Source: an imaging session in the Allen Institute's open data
# Fast motion quiets one mouse's visual cortex, except in a thin band of cells

A high-contrast grating racing across the visual field ought to be a powerful stimulus. In this mouse's primary visual cortex (V1) it left most imaged depths quieter than a blank screen did. The exception was a thin band, seen in two adjacent imaging planes, where nearly a third of the neurons preferred fast motion to slow. Cells above the band behaved in the opposite way. They fired for slow motion, especially while the mouse ran, fell to about a third of their blank-screen rate during fast motion, and fired again when it ended. Within a quarter of a millimetre of depth, the circuit treated speed in sharply different ways.

## The circuit and the experiment

In the textbook circuit, the visual thalamus drives layer 4, which drives layers 2 and 3 above it. Inhibitory neurons limit the response at each step, and running raises it. Thalamic cells follow faster changes than cortical cells do (Camillo and colleagues, Frontiers in Neuroscience, 2020), so some fast signals must be lost in cortex.

The mouse was a female of nearly seven months whose neurons, excitatory and inhibitory alike, made the calcium indicator jGCaMP8s. The indicator was tethered to ribosomes, which concentrates it in cell bodies. A two-photon microscope followed 2,612 neurons for about an hour, in eight stacked planes 400 µm wide, at 10.7 frames per second. Here "upper" cells lie at recorded depths of 81–161 µm, the "band" at 173–198 µm, and "deep" cells at 234–270 µm. A sparse top plane lay at 34 µm.

The mouse had no task. She watched gratings drift in eight directions, each for two seconds with one second of grey between. One kind of block varied contrast from 5% to 80% at a drift rate of 1 Hz. The other varied drift rate from 1 to 15 Hz, or 25 to 375 degrees per second, at 80% contrast. Stripe width was fixed, so speed and flicker rate rose together. Each block ran twice, with six minutes of grey at half time and 29 blank trials scattered throughout. She ran for two thirds of the session, typically at 42 cm/s, and stopped often.

The logged stimulus times lagged both the neurons and the mouse's own reactions by one second, and all times here are corrected for that. Absolute latencies depend on the correction, but differences between depths do not.

Most cells were visual: 87% distinguished among the stimuli, and 83% were tuned to the direction or orientation of slow gratings. Yet their large calcium transients, which probably mark bursts of spikes, were rare. The median cell made 1.1 per minute that stood well clear of the noise, each about 0.44 s wide and 39% above baseline. The busiest tenth of the cells made 41% of them. Rates below count these transients per cell per minute, and miss weaker firing.

## A thin band carries fast motion

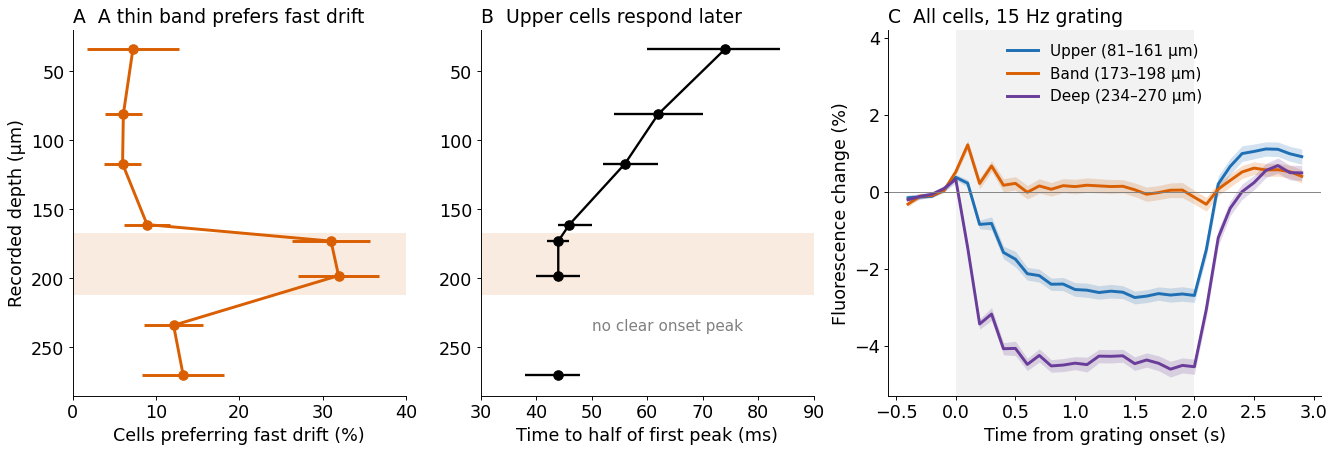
*A: cells responding more to 8–15 Hz than to 1–2 Hz drift. B: onset timing at 80% contrast. Bars are 95% intervals and orange shading marks the band. C: mean response to the fastest grating, shown during the grey shading. Zero is the moment before onset, when activity was still raised in the wake of earlier gratings.*

Across the whole population, 53% of cells preferred slow drift and 15% preferred fast. The fast cells were concentrated in depth. They made up 7% of upper cells, 31% of band cells and 13% of deep cells. The upper border was abrupt, rising from 9% to 31% between neighbouring planes. Of the 164 neurons that a 15 Hz grating drove above their blank-screen level, 111 lay in the band, which held only 28% of all cells. The band was still a mixture, since 41% of its cells preferred slow drift.

The fast cells reported the pattern, and did more than register flicker. About two thirds were tuned to its direction or orientation. On average their fluorescence rose 22% for the preferred direction, 13% for the opposite one, and hardly at all at right angles. The activity of 300 band cells identified the direction of a 15 Hz grating on 89% of held-out trials, where chance is one in eight. The same number of upper cells managed 54%, and deep cells 65%. At 1 Hz all three groups reached at least 88%.

The preference was stable: 97% of the fast cells picked out in the first half of the session kept it in the second. The band was also evident, though weaker, when the mouse was not running. It appeared in the cells' uncorrected fluorescence and only weakly in the tissue around them, so background glow does not explain it. Planes imaged at the same instant as the band planes lacked it, which argues against optical leakage between planes.

Timing suggests that the band is close to the input. Its cells reached half of their first response peak 44 ms after grating onset. Cells above followed in order: 46 ms at 161 µm, 56 ms at 117 µm, 62 ms at 81 µm and 74 ms at 34 µm. The delay from the band to 81 µm was 18 ms, with a 95% interval of 10–26 ms. It was clear for slow gratings and uncertain for fast ones. The deepest plane was as early as the band, but responded weakly.

My guess is that the band receives direct thalamic input, as layer 4 and the bottom of layer 3 do, and that fast signals largely fail at the next synapse. Superficial cells are known to favour slower drift than deeper ones (Muzzu and Saleem, Cell Reports, 2021). Cell bodies were smallest at 198–234 µm, about 10 µm across, and reached 12 µm in the deepest plane, which hints at a passage from layer 4 to layer 5.

However, the band's recorded depth is well short of the usual depth of layer 4, and no marker identified the layers. The same two planes carry nominal labels of 200 and 240 µm elsewhere in the records, so the order of the planes is more trustworthy than their depths. Depending on which depths are right, the flanking planes leave room for a band up to 70–120 µm thick, not far from the thickness of a whole layer.

## Above and below the band, fast motion suppresses

Upper cells made 4.0 transients per minute during 1 Hz gratings and 1.6 during blanks. At 15 Hz they made 0.5, about a third of the blank rate. The drop was about half as large at rest as during running. Deep cells fell from 2.3 during blanks to 0.7. The band as a whole stayed at its blank rate of 1.6, because its excited and suppressed cells cancelled.

In all, the fastest grating significantly suppressed 27% of neurons, or about a fifth with the strictest removal of background glow, and excited 6%. Suppression was commonest below the band, where it affected 48% of cells, against 20% of upper cells. Deep cells also fell fastest, completing most of their drop within 0.2 s. That speed argues against dimming by changes in blood flow, and the effect remained after allowing for running and slow changes over the session.

A plausible mechanism is that fast input recruits inhibitory neurons that can keep up with it, while excitation onto their targets cannot. Withdrawal of ongoing excitation would look the same in calcium signals. One result goes against the simplest version, in which the band itself silences its neighbours. On repeats of the same fast grating, upper cells were more active when the fast cells were more active. Shared fluctuations outweighed any push and pull between them.

## Cells fire when fast motion ends

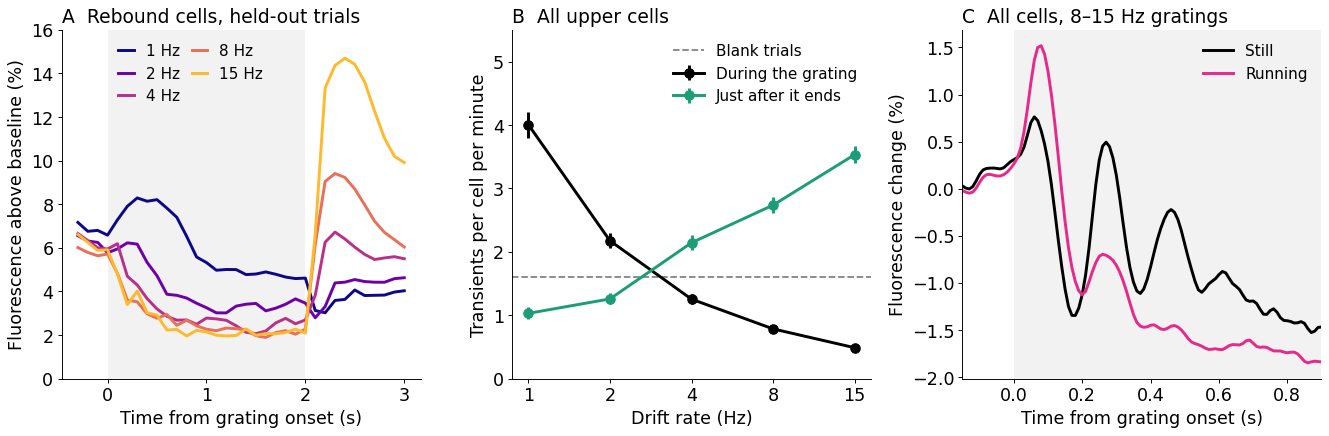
*A: rebound cells chosen in the first half of the session and shown in the second. B: upper-cell activity during gratings and 0.2–0.6 s after them, with standard errors. C: the population's first second of fast motion.*

When a 15 Hz grating gave way to grey, upper cells jumped from 0.5 to 3.5 transients per minute. That is twice their blank rate, and nearly their average during a slow grating. The aftermath mirrored the response at every speed: the less upper cells fired during a grating, the more they fired after it. The two curves crossed between 2 and 4 Hz. After a 1 Hz grating the cells dipped to 1.0, below their blank rate.

A tenth of all neurons, 274 cells, rose significantly above their pre-stimulus level after 15 Hz drift. Fewer than 1% did so after 1 Hz drift. These rebound cells made up 17% of the planes at 81 and 117 µm and 18% of the deepest plane, but only 5% of the band. Their fluorescence peaked 0.4 s after the grating vanished, and 95% of those found in the first half of the session rebounded again in the second.

The rebound carried little information about direction. Only 17% of rebound cells were tuned to the direction that had just ended. A motion aftereffect would make cells rebound mainly after motion opposite to their preference. That was true of 40 of 251 tuned cells, close to the 31 expected by chance.

Nor did the rebound need running. Upper cells made 3.5 transients per minute whether the mouse ran or stood, although the rebound cells' fluorescence rise was about a fifth larger during running. It is therefore unlikely to signal a mismatch between locomotion and visual flow. Muzzu and Saleem likewise traced responses to a suddenly halted grating to ordinary speed preferences, although running enhanced those responses.

Release from inhibition is the obvious explanation, but visible suppression did not predict which cells rebounded. Significantly suppressed neurons were no more likely to do so than the rest, at about 10% in each group. The plane at 234 µm had the most suppression, yet only 3% of its cells rebounded. Release remains possible, because calcium cannot show inhibition in a cell that is already silent. Another guess is that fast motion fatigues a shared source of inhibition, and only some cells are excitable enough to take advantage when it ends. The cells could also be responding to the grating's disappearance itself, including any small, unmeasured step in screen brightness.

## At rest, the circuit rings at 5 Hz

When the mouse was still, a fast grating set off a damped oscillation. The population peaked about 0.06, 0.27 and 0.47 s after onset, a rhythm near 5 Hz. The second peak stood 1.5% above its neighbouring troughs. It rose above them on 90% of the 61 still trials, where chance and blank trials gave about half. Running enlarged the first peak, but cut the second to 0.5% and all but removed the third.

The rhythm belonged to the circuit, because its timing was nearly the same for gratings drifting at 4, 8 and 15 Hz. It was strongest when the animal moved least, which argues against shaking of the brain. The end of a slow grating produced a similar pattern, with two dips about 0.2 s apart.

Electrical recordings have shown stimulus-evoked 5 Hz oscillations in mouse V1 that are stronger during immobility and grow with familiarity (Gao and colleagues, Journal of Neuroscience, 2021). This is probably the same rhythm, seen in the calcium of cell bodies. Alternating excitation and delayed inhibition could produce it, either within cortex or in the loop with thalamus. This session cannot separate the two or test the role of familiarity.

## Running widens the split between slow and fast cells

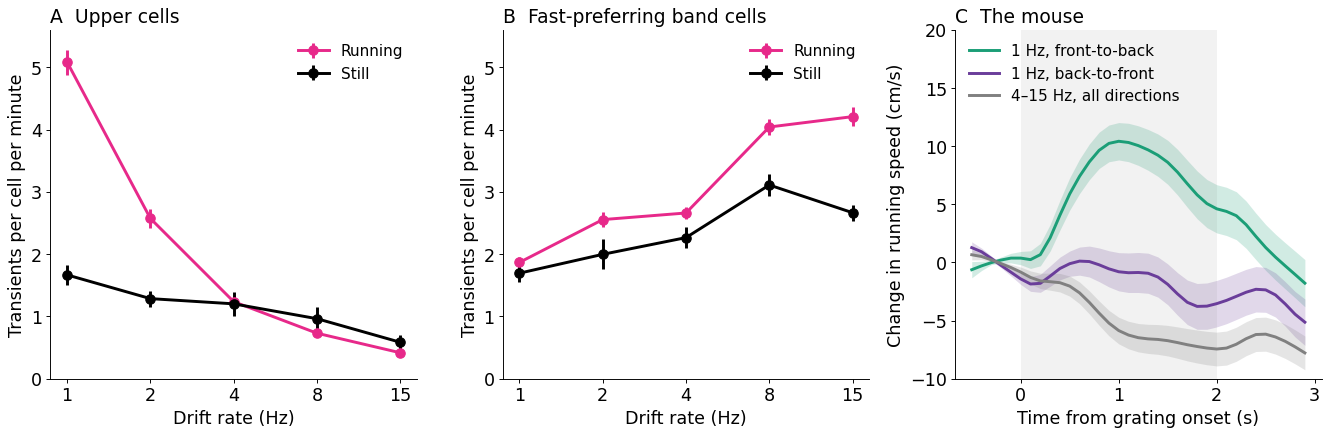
*A and B: activity during running (above 10 cm/s) and stillness (below 3 cm/s). C: speed changes on trials that began with the mouse already moving. Bars and coloured shading are standard errors.*

Running tripled the activity of upper cells during 1 Hz gratings, from 1.7 to 5.1 transients per minute, and doubled it at 2 Hz. At 4 Hz both states gave about 1.2, although a small gain of about 0.4 emerged once slow changes over the session were allowed for. At 15 Hz the running rate was slightly lower, 0.4 against 0.6, but the same allowance removed this reversal. The upper population thus favoured the slowest over the fastest grating about threefold at rest and twelvefold during running. The pattern appeared in both halves of the session, and on trials when running speed was steady.

The band's fast cells gained at the other end of the range. Running raised their rate from 2.7 to 4.2 at 15 Hz, and barely changed it at 1 Hz, from 1.7 to 1.9. In the thalamus, running is reported to enhance responses to high temporal frequencies (Aydın and colleagues, Nature Communications, 2018). The fast cells may inherit that boost, but the total activity of upper cells did not reflect it.

Tuned upper cells still benefited at intermediate speeds. The gap between their responses to preferred and perpendicular gratings grew 3.1-fold with running at 1 Hz, 2.7-fold at 4 Hz and an uncertain 1.6-fold at 15 Hz. At 4 Hz, then, running strengthened the tuned signal much more than it raised total activity. One possible explanation is that running amplifies both the excitation and the inhibition that a stimulus recruits, and that inhibition takes a growing share as speed rises.

## Slow front-to-back motion speeds up the mouse

Slow motion also changed behaviour, although nothing was rewarded. When the mouse was already moving, a 1 Hz grating of at least 20% contrast drifting roughly front to back, by the usual convention for these displays, made her accelerate by 9.1 cm/s within about a second. Back-to-front drift gave a change of −0.7 cm/s. Each figure rests on 112 trials, with a standard error near 1.5 cm/s, and the difference held in both halves of the session.

At 2 Hz and above, the two directions no longer differed. Gratings of 4–15 Hz were followed by slowing of about 5 cm/s on average over the same interval. She also slowed without any grating, by 3 cm/s at arbitrary moments on a grey screen and by about 10 cm/s on the few blank trials.

Front-to-back flow is what a mouse sees when she moves forward, so this may be a visuomotor reflex. The drift rate that moved her was also the one that best drove the upper cells. That does not show that V1 caused the acceleration, since subcortical motion pathways could do so. It does mean that stimulus and running are not independent, even in passive viewing.

## Faint gratings evoke nearly as much activity as strong ones

Slow gratings needed very little contrast. The population made 1.5 transients per cell per minute during blanks, 2.7 at 5% contrast, 3.7 at 20% and 2.9 at 80%. Differences in running and slow changes over the session explained about half of the decline at high contrast. Only half as many cells were detectably tuned at 5% contrast as at 80%. Even so, the whole population identified the direction of the faintest grating on 96% of held-out trials, and 300 cells did so on 76%.

Many individual cells preferred weak stimuli. Among 1,257 with repeatable tuning, 54% responded best at 20% contrast or less, a range that covers three of the five contrasts tested. More tellingly, about 35% responded significantly more at 10–20% than at 80%, against 21% that did the reverse. Of the cells that peaked at low contrast in the first half of the session, 85% again responded more to their favourite faint grating than to its 80% version in the second.

Millman and colleagues (eLife, 2020) described similar cells in layers 2 and 3. In their account, VIP interneurons release the circuit from inhibition at low contrast, and somatostatin interneurons restrain it at high contrast. That mechanism may apply here, though cell types were not identified. They also found that low-contrast preference faded in deeper layers. Here the share of cells peaking at low contrast stayed at roughly 50–60% from 81 to 270 µm, so neither the band nor the planes beneath it showed that mark of a deeper layer.

## What remains uncertain

Responsiveness wandered over minutes. During running, the identical 1 Hz, 80% grating drew 4.2, 5.5, 3.2 and 4.6 transients per minute from upper cells in the four successive blocks. It was more effective among fast gratings than among other slow ones, as adaptation would predict. But block order was fixed, and no pupil or eye measurements were available, so changing arousal could explain this too. Eye movements could also contribute to the responses to motion.

One part of the field contained bright specks and fewer visually driven cells, 72% against 91% elsewhere, which may indicate unhealthy tissue. Fast cells were just as concentrated in the band outside that patch. The patch was worst from 198 µm down, and the deepest plane was clear only at its edges, so the band's lower border is less secure than its upper one. This is also one column in one mouse. Whether the band is a general feature of V1, and whether its cells are the ones the thalamus contacts, requires other animals and an anatomical label.

